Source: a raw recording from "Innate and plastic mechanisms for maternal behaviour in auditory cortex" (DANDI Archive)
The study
Virgin female mice are co-housed with a mother and litter and tested for pup retrieval every 12 hours. The authors image excitatory or inhibitory neurons in auditory cortex while playing pure tones, pup distress calls, or calls made faster or slower, to ask how much sensitivity to calls is innate and how much depends on experience.

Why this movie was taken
It is one of many recordings made across stages (naive, 24 h before first retrieval, first retrieval, 24 h after); this one is from the first-retrieval stage. One grey panel shows a calcium indicator (type not recorded) in excitatory neurons in vivo; a cell brightens as calcium rises with firing. Pup calls with altered intervals between syllables were played, but sound times are not stored, so brightening cannot be matched to a call. The clip covers 59.14 s (232 frames, about 0.26 s apart), an excerpt from raw frames 29-262 of 1220. A 3-frame running mean (0.8 s) blurs fast changes; contrast is fixed, gamma 0.7. Motion and bleaching are uncorrected. Scale and orientation are unknown. It was not selected for its content and may be uneventful.

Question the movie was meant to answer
Do excitatory neurons change brightness during the recording, and if so which ones, when and for how long?

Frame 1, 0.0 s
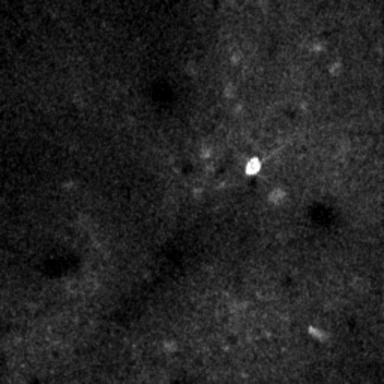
Excitatory neurons of a living mouse's auditory cortex fill this plane, embedded in neuropil, the felt of dendrites and axons through which they exchange signals. When such a neuron spikes, voltage-gated calcium channels open, calcium enters and binds the indicator, and the cell brightens; pumps and buffers then clear the calcium over a longer time than the spike itself. In auditory cortex generally, responses to sound are often sparse, with few cells firing to any one call. The experiment asks whether pup calls with altered syllable timing drive these cells in a female who has just begun retrieving pups.

At this moment most of the population looks quiet or weakly labelled: perhaps a dozen somata stand only faintly above the neuropil. One compact neuron far outshines them, with a thin process, probably a dendrite, running from its soma. It may be firing strongly, but heavy indicator expression or chronically raised calcium in an unhealthy cell would look the same; only a later rise or fall can separate these. A short, elongated bright structure far from it may be a tilted soma or a stretch of dendrite. The dark, unlabelled patches are probably blood vessels or their shadows.

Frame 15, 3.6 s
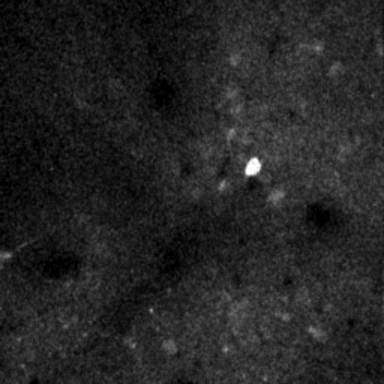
The brightest neuron is active, not merely heavily labelled. Its dendrite lights up along its length by 0.5 s, with a shorter process on the opposite side of the soma, and both fade by about 2 s. Probably a burst of spikes travelled back into the dendrites and opened calcium channels there. Thin dendrites, with more membrane per volume, generally clear calcium faster than the soma, which stays too bright for the display to show much of its own decay. High baseline expression may still add to its brightness.

Other cells follow one by one. A small structure beside this neuron, a soma or a dendrite cut across, brightens by 1.8 s and is fading by 3.6 s. A cell at the edge of the imaged field, with a thin process, appears by 3.1 s and remains lit, while the distant elongated structure dims, as if recovering from earlier activity. Most faint somata hold steady, which fits sparse, staggered firing. From about 2.8 s, however, the neuropil also begins to brighten, first near the elongated structure, so many fine dendrites or axons are probably becoming active together, whether sound-driven or spontaneously.

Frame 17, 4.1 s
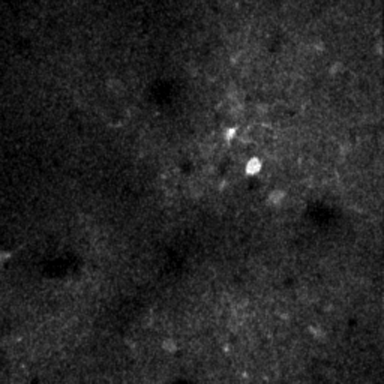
A second neuron, close to the brightest one, has probably begun to fire, and it does so during a wider wave of activity. Its soma is barely above the neuropil at 3.6 s, brighter at 3.8 s and strongly lit by 4.1 s, with short stubs where processes leave it. Calcium entering faster than pumps remove it would give this climb, though the frame averaging stretches the onset. Neuropil across much of the plane climbs with it, to roughly 12-15% above its usual level by 4.1 s, most strongly around and above this neuron. In other cortex, such neuropil signals reflect activity summed over many axons and dendrites (PMC5519560).

Meanwhile the brightest neuron begins to dim, its soma now showing internal texture, as expected if calcium is being cleared after its burst. The small structure beside it and the edge cell's thin process also fade, so not every element joins the wave.

Thin, curved processes also appear near the newly lit cell by 4.1 s, and similar strands farther away. They may be its dendrites or parts of other active cells, since no continuous link is visible. A slight depth shift could add to them, but would not by itself brighten neuropil this broadly.

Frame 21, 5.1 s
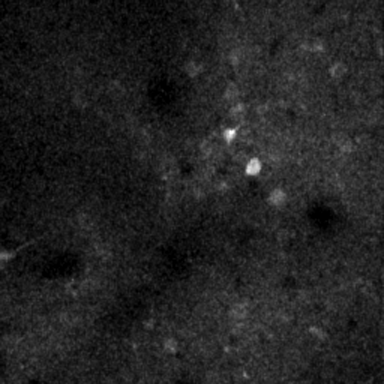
The second neuron holds its calcium high for the whole second, so it has probably fired several spikes, or its indicator releases calcium slowly. Its soma stays strongly lit and tapers into short processes at its corners, a shape that fits a pyramidal cell. The brightest neuron keeps dimming evenly as calcium is cleared, still slowly compared with its dendrite.

The wave in the neuropil ends: its brightness stays near its peak until about 4.6 s and is back near its usual level by 5.1 s. The fine curved strands beside the second neuron fade by 4.6 s, as do similar strands farther away, while the soma stays bright, so brief shared activity of thin processes is a good explanation. Meanwhile faint rounded somata emerge near the vessel-like dark patch and above the second neuron, some with paler centres, as when indicator is kept out of the nucleus. They may be weakly active cells joining the wave, or cells moved slightly into the plane, so I would not count them firmly as firing.

The edge cell's process, dim at 4.1 s, is clearer and longer from 4.4 s. Its soma also dips and recovers, so renewed calcium entry fits better than movement alone.

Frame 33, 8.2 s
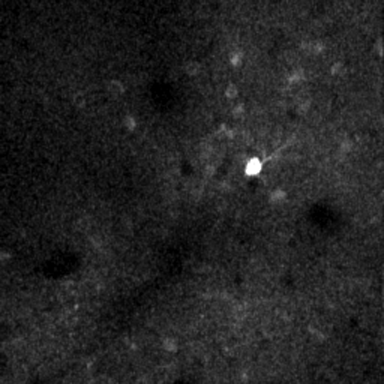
The brightest neuron fires again. Its calcium keeps falling until about 7.2 s, though still well above its neighbours', then jumps between 7.7 and 8.2 s, and the same dendrite lights up with it. The repeat supports a spike burst spreading back into that dendrite. What remained before the second burst was at least partly calcium not yet cleared from the first; high indicator expression could add to it, but the continuing decline gives no sign of a steady raised baseline.

The second neuron has stopped firing: its soma fades steadily from 5.1 s and is weak by 7.2 s, the gradual fall expected as calcium is pumped out. The edge cell's process fades by about 6.1 s.

Other elements take their turns. A soma beyond the vessel-like dark patch brightens abruptly by 6.7 s, then decays. A pair of puncta beside a quiet rounded soma, probably dendrite or axon fragments, light from 6.1 s with a fine upright process and fade by 8.2 s; the rounded soma itself does not change. Two upper somata rise by 7.7 s. Somatic firing remains sparse and staggered, though the faint ring-shaped somata could still reflect a depth shift.

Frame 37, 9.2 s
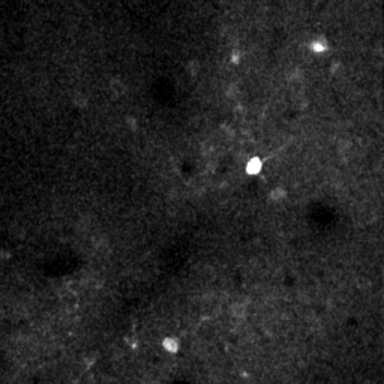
Two more neurons, far apart on opposite sides of the plane, fire within about half a second of each other. One, in the upper group, starts to brighten by 8.4 s and climbs through 9.2 s. Its intense core, set in a dimmer halo, may be a soma only partly in the plane. The other, a rounded soma, rises slightly by 8.7 s and steeply by 9.0 s. Both were already faintly visible, and many neighbours stay dim or fade slightly, so calcium entry during spiking explains these rises better than a depth shift. Shared input, perhaps from a call, could link them, but so could chance.

The punctum and fine process beside the rounded soma brighten with it. The same punctum lit near 6.4 s while this soma stayed quiet, so it can be active alone; it is probably part of another cell that shares some input, or less likely a dendrite of this one with its own local events.

The brightest neuron is past its second burst. Calcium in its long dendrite peaks near 8.4 s and is mostly cleared by 9.2 s, while the soma remains too bright to show its decay, the same sequence as after the first burst.

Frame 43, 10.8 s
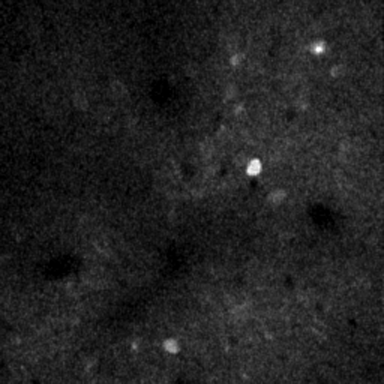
The population is now mainly clearing calcium, and no new neuron clearly begins to fire. The two neurons that lit nearly together at opposite sides of the plane both decline over about 1.5 s without another rise, which fits one brief burst each, followed by pumping and buffering. The rounded soma fades steadily; the upper cell keeps its intense core longer, so it probably took up more calcium or holds more indicator.

The brightest neuron repeats its earlier sequence: its dendrite shortens toward the soma and is almost lost by 10.0 s, while the soma dims more slowly and shows internal texture by 10.2 s. It still outshines every other cell, as expected this soon after two bursts.

Part of the fading is probably movement. The whole plane drifts sideways between about 10.2 and 10.8 s, by less than a tenth of a soma's width, one upper soma becomes more ring-like, and fine strands and puncta disappear across the plane, as a small depth shift alongside the drift would cause. The losses of thin processes are therefore weaker evidence of calcium clearance than the gradual dimming of somata.

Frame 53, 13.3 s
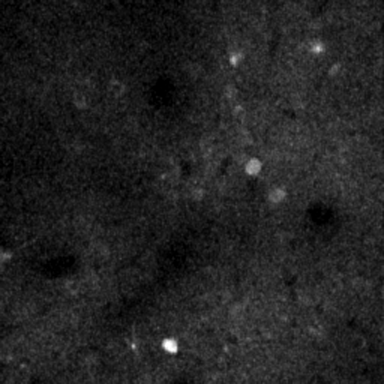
The rounded soma fires again, and more strongly than before. Its calcium is only starting to turn up at 11.3 s, climbs steeply from 11.5 s to a peak near 12.0 s and stays high through 13.3 s, so a burst of several spikes is likely. The punctum, its small partner and the fine process beside it light with the soma, as near 9 s. Because these parts also lit without the soma near 6.4 s, common timing need not mean a common cell: a neighbour or axon sharing its input fits at least as well as a dendrite. These thin parts fade first.

The edge cell and its process also reactivate by 12.0 s, and an upper soma brightens from about 12.5 s.

The brightest neuron keeps clearing calcium and is now dimmer than the rounded soma. Its earlier brightness was therefore largely lingering calcium rather than a high baseline. The upper cell with the intense core also keeps dimming. Faint rings emerging elsewhere by 13.3 s may reflect a depth shift.

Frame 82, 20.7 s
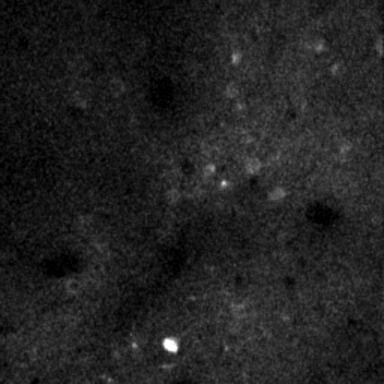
Activity passes to new cells while earlier ones clear calcium. The upper soma that began rising near 12.5 s peaks around 14.6 s, then fades for about six seconds, as after a strong burst. Near 17 s the neuron that fired second in this movie fires again, more weakly, together with a ring-shaped soma across the vessel-like patch. A central soma near the originally brightest neuron has lit by 18.2 s, rises again at 19.2 s and is fading by 20.7 s, when a compact spot beside it lights. The spot is the small structure that brightened near 2 s, so it is a repeatedly active element, either a small part of a soma or a dendrite cut across. A neighbouring soma stays steady, so local firing fits better than a depth shift.

The rounded soma peaks again near 15 s, dims by 18.2 s and shows texture, then brightens at 19.5 s together with the punctum, its fine process and a long curved strand. Shared input remains as likely as a shared cell.

The originally brightest neuron is now only modestly above the neuropil, so most of its early glow was activity-related calcium. Its very slow decline may include continued sparse spiking. The edge cell fades by 18.2 s.

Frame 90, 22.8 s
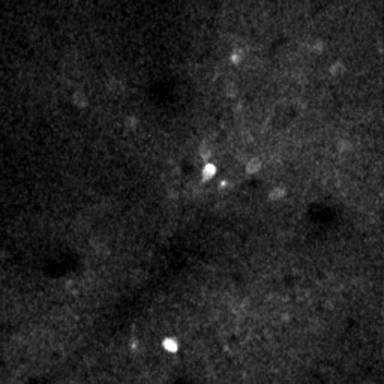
The soma next to the compact spot, in the central cluster, now fires a strong burst. Its calcium stays low through 21.8 s, edges up at 22.0 s and climbs steeply by 22.5 s, holding high at 22.8 s, so several spikes in quick succession are likely. The soma narrows toward one side, probably where a process leaves it, and a faint extension on the opposite side brightens too; that could be its dendrite or an overlapping neighbour. Two nearby somata stay nearly steady, which argues against a depth shift.

The compact spot dims by 21.5 s, then brightens again with this soma. It may be part of the same cell's dendrite, but it also lit at 20.7 s while the soma was fading, so a separate element sharing some input remains possible.

The rounded soma keeps its calcium high throughout, probably through continued spiking or slow clearance, and its punctum and fine process become clearer by 22.5 s. Faint rings and curved strands emerging elsewhere may reflect slight movement in depth.

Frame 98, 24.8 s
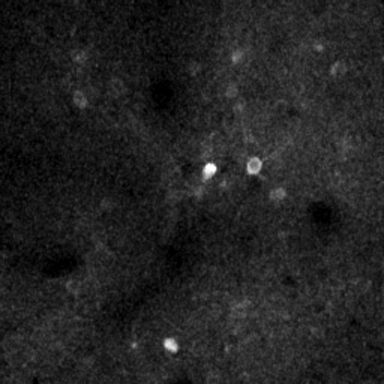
The neuron that was brightest at the start fires again after some fifteen seconds of clearing calcium. Its soma is flat through 24.6 s and jumps by 24.8 s; because the averaging spreads onsets, the rise may still be under way. It is in the same place beside the central firing neuron, and the same long dendrite lights with the short process opposite. It now lights as a ring around a darker centre: the cytoplasm has taken up calcium while indicator in the nucleus, if present, does not yet show it. The soma just beyond it hardly changes, so a depth shift cannot explain the jump.

The central neuron keeps its calcium high for these two seconds, through slow clearance or continued spiking. The faint extension above it peaks near 23.0 s and proves to be a separate, touching soma, which fires briefly and then fades, as does the compact spot.

The rounded soma dims, and its punctum weakens too. The soma by the upper vessel-like patch that fired near 7 s brightens again at 23.3 s and decays within about a second, and two ring-shaped somata beyond it follow by 24.6 s. Neuropil there brightens in the same seconds, so real activity is more likely than depth movement.

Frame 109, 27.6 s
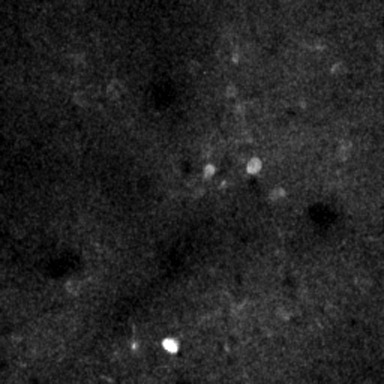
The originally brightest neuron completes its third strong burst: its calcium peaks near 25.3 s, when its long, straight dendrite and the short process opposite are clearest. The dendrite loses half its added calcium signal in about half a second and is nearly lost by 26.1 s, while the soma takes about two seconds, so this dendrite clears calcium faster. The soma's dark centre fills in by 26.1 s and then matches or slightly outshines the rim. Nuclear indicator is therefore probably present, with calcium reaching it late and lingering. In cultured hippocampal neurons the nuclear envelope itself did not measurably delay calcium (PMC1950097), so diffusion from the rim and slow buffering or unbinding in the nucleus are better candidates than a barrier. A slight depth shift is unlikely beside steady neighbours.

The central neuron shows only steady clearance. The compact spot between these two neurons peaks again near 26.6 s while both somata decline, so it is probably a separate element.

The rounded soma fires again by 25.3 s and stays high, and its punctum and fine process light with it once more. Given that the punctum can also light alone, this points to shared timing rather than proving a shared cell. Upper rings fading and emerging may still include slight depth movement.

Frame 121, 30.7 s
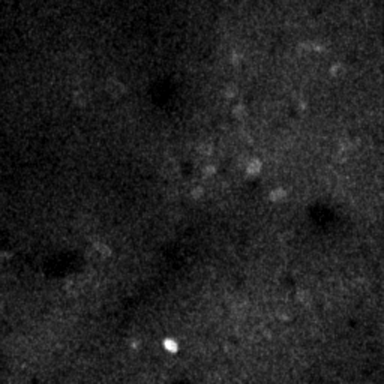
The population is mostly clearing calcium, apart from the rounded soma, which is probably driven again near 28 s. Its signal, sagging to 27.1 s, climbs back to its ceiling by 28.2 s, with its punctum and fine process; the process is nearly lost again by 29.7 s and the punctum weakens, while the soma stays far brighter than any other cell.

The originally brightest neuron and the central neuron both dim smoothly over the three seconds, as expected when pumps and buffers lower calcium without further strong firing. The former's soma looks patchy by 30.7 s, but its centre stays about as bright as its rim, so no dark nucleus has returned; dimness and noise explain the texture. The compact spot between these neurons fades too.

The main other activity is in fine processes below the vessel-like patch beyond the central group. Several short strands appear together by 28.2 s, stay clear at 28.7 s and are mostly gone by 29.7 s. The surrounding neuropil brightens by about a tenth at the same time, so this is probably a local wave of activity in dendrites or axons rather than a depth shift, though a shift may explain the pale rings that emerge later.

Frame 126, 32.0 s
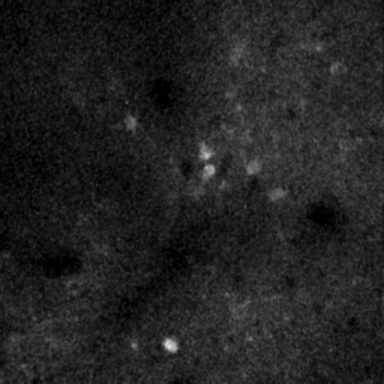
Three neurons load calcium in turn, so the lull ends with a small, staggered group of active cells. The soma near the upper vessel-like patch, indistinguishable from neuropil at 30.7 s, appears by 31.0 s, peaks around 31.5 s and is slightly dimmer by 32.0 s, as after a brief burst; it did the same near 7 and 23 s. The central neuron that burst at 22.5 s climbs from 31.0 s to a plateau near 31.5 s, much more weakly than then. The soma touching it on its upper side starts almost with it and keeps rising through 32.0 s, so it may still be spiking. These two touching neurons, and the vessel-side soma, also rose within about a second of one another near 23 s. The repeat makes shared input or a connection more likely, without excluding chance.

A slight depth shift probably occurs near 31.5 s, when pale rings fade and an upper spot becomes diffuse. It may sharpen the central rises, but they are graded and outlast it, which favours firing.

The rounded soma finally dims and shows texture by 32.0 s, and the originally brightest neuron beside the active pair also fades, consistent with calcium clearance.

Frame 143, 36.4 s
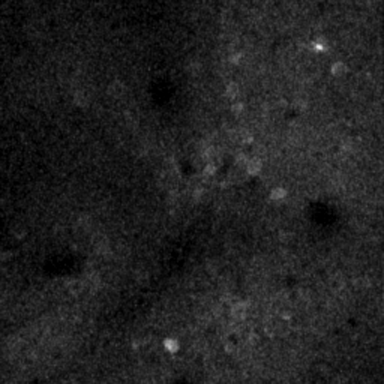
The population spends most of this interval clearing calcium, until one neuron fires abruptly at the end. The upper cell with the intense core, the one that burst near 9 s, stays faint through 35.6 s and is strongly lit by 36.4 s. A ring-shaped soma close by barely changes, so spiking explains the jump better than a depth shift. The light is again a compact core in a dim halo, as if only part of the soma, or a thick dendrite, lies in the plane.

The three neurons active near 31.5 s show no second burst. The soma near the upper vessel-like patch is almost lost by 33.5 s. In the touching pair, the upper soma is already falling by 32.8 s; its partner dims more slowly, perhaps because it took up more calcium. The rounded soma also declines gradually but remains well above neuropil.

Near 34.8 s the second neuron of this movie fires weakly for a third time, while neuropil over much of the plane brightens by several percent and recovers within about a second, so many processes were probably briefly active together. Pale rings and fine strands that come and go near 33 s may be part of such activity or slight depth movement.

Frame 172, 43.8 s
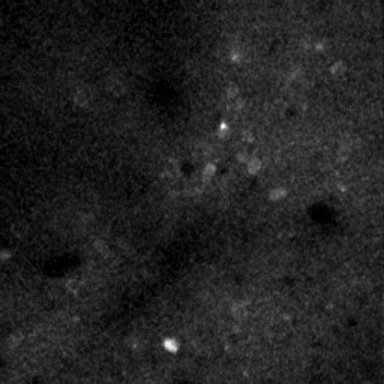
The network keeps firing as small groups active in turn. The upper cell with the intense core holds its calcium until about 37.1 s, then clears it over about six seconds without another burst. As it begins to clear, the rounded soma, the edge cell and an elongated soma by the lower vessel-like patch all show small, brief rises near 37.3 s. Another upper soma rises by 37.6 s, peaks near 38.1 s and then fades over several seconds.

The originally brightest neuron fires weakly by 39.9 s: its cytoplasm lights as a ring, peaks near 40.2 s and dims, with no clear dendrite this time, and its centre catches up with the rim by about 42 s. Too few spikes to load the dendrite visibly would fit. By 41.2 s the rounded soma bursts again, its punctum brightening with it and fading sooner. The edge cell and its long process light in the same interval, as does a soma near the lower vessel-like patch; shared input is possible, but so is chance.

At 43.8 s a compact spot, absent at 42.5 s, shines at one end of a dim body, perhaps part of a soma or a thick dendrite, and the central neuron below it brightens too. Nearby bright somata stay steady, favouring firing for the spot; a slight depth shift may explain the fainter rings.

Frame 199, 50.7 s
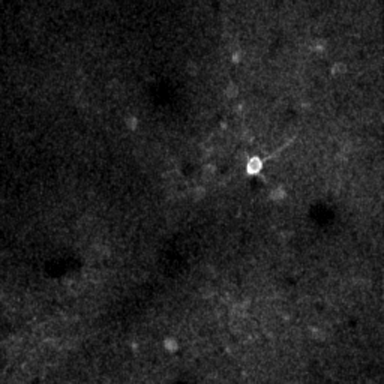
The originally brightest neuron fires a very strong burst at the end of an interval spent mostly clearing calcium. Its soma is faint at 49.7 s and by 50.7 s outshines every other cell, as a ring around a darker centre, with the same long straight dendrite and short opposite process lit again, probably by spikes invading them. The centre was also dark early in its bursts near 25 and 40 s, which fits calcium reaching nuclear indicator late. The adjacent soma stays steady, so depth movement cannot explain the jump.

Earlier, the compact spot loses its calcium within about two seconds, while the central neuron below it peaks near 45.3 s and fades slowly. An elongated soma by the lower vessel-like patch lights by 45.1 s and is nearly lost by 48.4 s, as after a brief burst. The upper cell with the intense core rises weakly near 47 s. The rounded soma declines apart from a small rise near 48 s. Its punctum then brightens through 49.4 s while the soma keeps falling, a second clear case of the punctum acting alone.

Horizontal strands seen only at 49.7 s, while neuropil elsewhere is falling, are probably briefly active dendrites or axons. The soma near the upper vessel-like patch emerges at 50.7 s, possibly firing alongside the brightest neuron.

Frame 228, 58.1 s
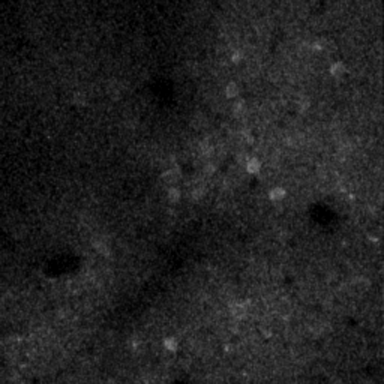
The originally brightest neuron clears its burst while the rounded soma fires again, the two partly overlapping. In the brightest neuron, the long dendrite shortens by 52.0 s and is lost by 53.3 s, whereas the soma stays near its peak to about 52.2 s, perhaps through further spiking, and then dims over about six seconds. Its dark centre matches the rim by 52.0 s and outshines it by 53.3 s, as after its earlier bursts, so calcium reaching nuclear indicator late and lingering there gains support.

The rounded soma has jumped by 52.0 s together with its punctum and upright fine process. These thin parts weaken at 53.3 s and light again near 54 s, when the soma only pauses in its decline. A separate cell firing twice, or a second weak burst hidden by slow somatic clearance, would both fit. All then decline.

Two neighbouring central somata brighten in turn, one briefly at 54.3 s, the other by 56.8 s; each rises and decays while its neighbour holds steady, so weak firing is more likely than depth movement. The soma near the upper vessel-like patch is gone by 52.0 s; its earlier transients were also brief, so it probably fired for a moment at 50.7 s.

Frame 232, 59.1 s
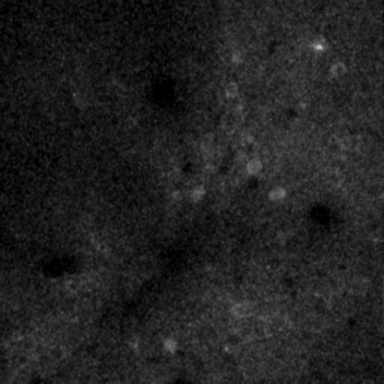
The upper cell with the intense core begins to fire again as the clip ends, apparently its third burst after those near 9 and 36 s. Its calcium stays low through 58.6 s, then rises at 58.9 s and further by 59.1 s, so spiking may be continuing. Its light is once more a compact core in a dim halo, and this repeated pattern favours one recurrently active cell.

A slight depth shift probably overlaps this onset: the neighbouring soma opens into a ring and small puncta near the vessel-like patch fade. Yet most somata change little, so movement alone is unlikely to explain the core's steep rise. One central soma brightens more gently from 58.6 s, which could be weak firing or that shift.

The rounded soma stays modestly lit without a new burst, its calcium still clearing. Over the minute, a few neurons fired repeatedly and at different times; whether calls drove them cannot be told here.

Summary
Excitatory neurons in auditory cortex fire mostly sparsely and in turn over this minute, with occasional shared episodes. Spikes let calcium in within about half a second, and pumps and buffers clear it over several seconds, so a soma reports recent firing long after a burst. One central neuron with a long dendrite is the brightest cell at the start and the most strongly recurrent: it bursts by 0.5 s, at 8 s, at 25 s and at 50.7 s, with its dendrite lit each time, and weakly near 40 s without it. The rounded soma rises near 9, 12, 15, 19.5, 25, 28, 41 and 52 s. A second central neuron bursts at 22.5 s and more weakly near 18–19, 32 and 45 s, with a touching neighbour that joins it near 23 and 32 s. The upper cell with the intense core fires near 9, 36 and 59 s. Near 4 s the neuropil over much of the plane brightens by 12–15% for about two seconds while several cells and fine strands light, so many processes were active together; weaker neuropil rises recur. Most other somata stay dim or change weakly, and slight movement may explain some faint rings and strands.

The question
The movie answers this partly. Some excitatory neurons clearly change brightness. The brightest neuron has fallen almost to its neighbours' level by 22.8 s, when the second central neuron and the rounded soma are strongly lit, then lights again at 25 and 50.7 s. The upper cell is bright at 9.2 and 36.4 s, dim at 22.8 s, and rising again at 59.1 s. Brief somatic events last about two seconds and strong ones more than seven; the rounded soma stays raised longer because its bursts overlap. Durations of firing itself remain uncertain, since clearance, frame averaging and display saturation hide spike timing. The faintest cells are ambiguous because of neuropil signal and possible depth movement. Whether calls drove any event cannot be told.

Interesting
1. The brightest neuron's dendrite loses calcium sooner than its soma after all four strong bursts. After the one at 25 s the dendrite halves in about half a second and the soma in two. Backpropagating spikes and a higher membrane-to-volume ratio could explain this. I am fairly confident of the difference, less of the cause, because dim parts vanish into noise and saturation hides some somatic decay. Fast unsaturated imaging with electrical recording would test it.

2. The same neuron lights as a ring near 25, 40 and 50.7 s, and its dark centre catches up with the rim within about 1.3–2 s. The same sequence occurs at bursts of this cell in another recording of the same plane. Calcium may reach nuclear indicator late and linger, which could matter for activity-dependent transcription. The nuclear envelope showed no measurable delay in cultured hippocampal neurons (PMC1950097), so diffusion or slow nuclear buffering is a better candidate than a barrier. My confidence is moderate. A nuclear-targeted indicator would test it.

3. The punctum and fine process beside the rounded soma often light with it, but they light alone near 6.4 and 49.4 s, and in another recording of the same plane they light several times while this soma is quiet. They probably belong to a different cell that sometimes shares its input; a dendrite with independent local events is less likely. Volumetric tracing of the process would decide.

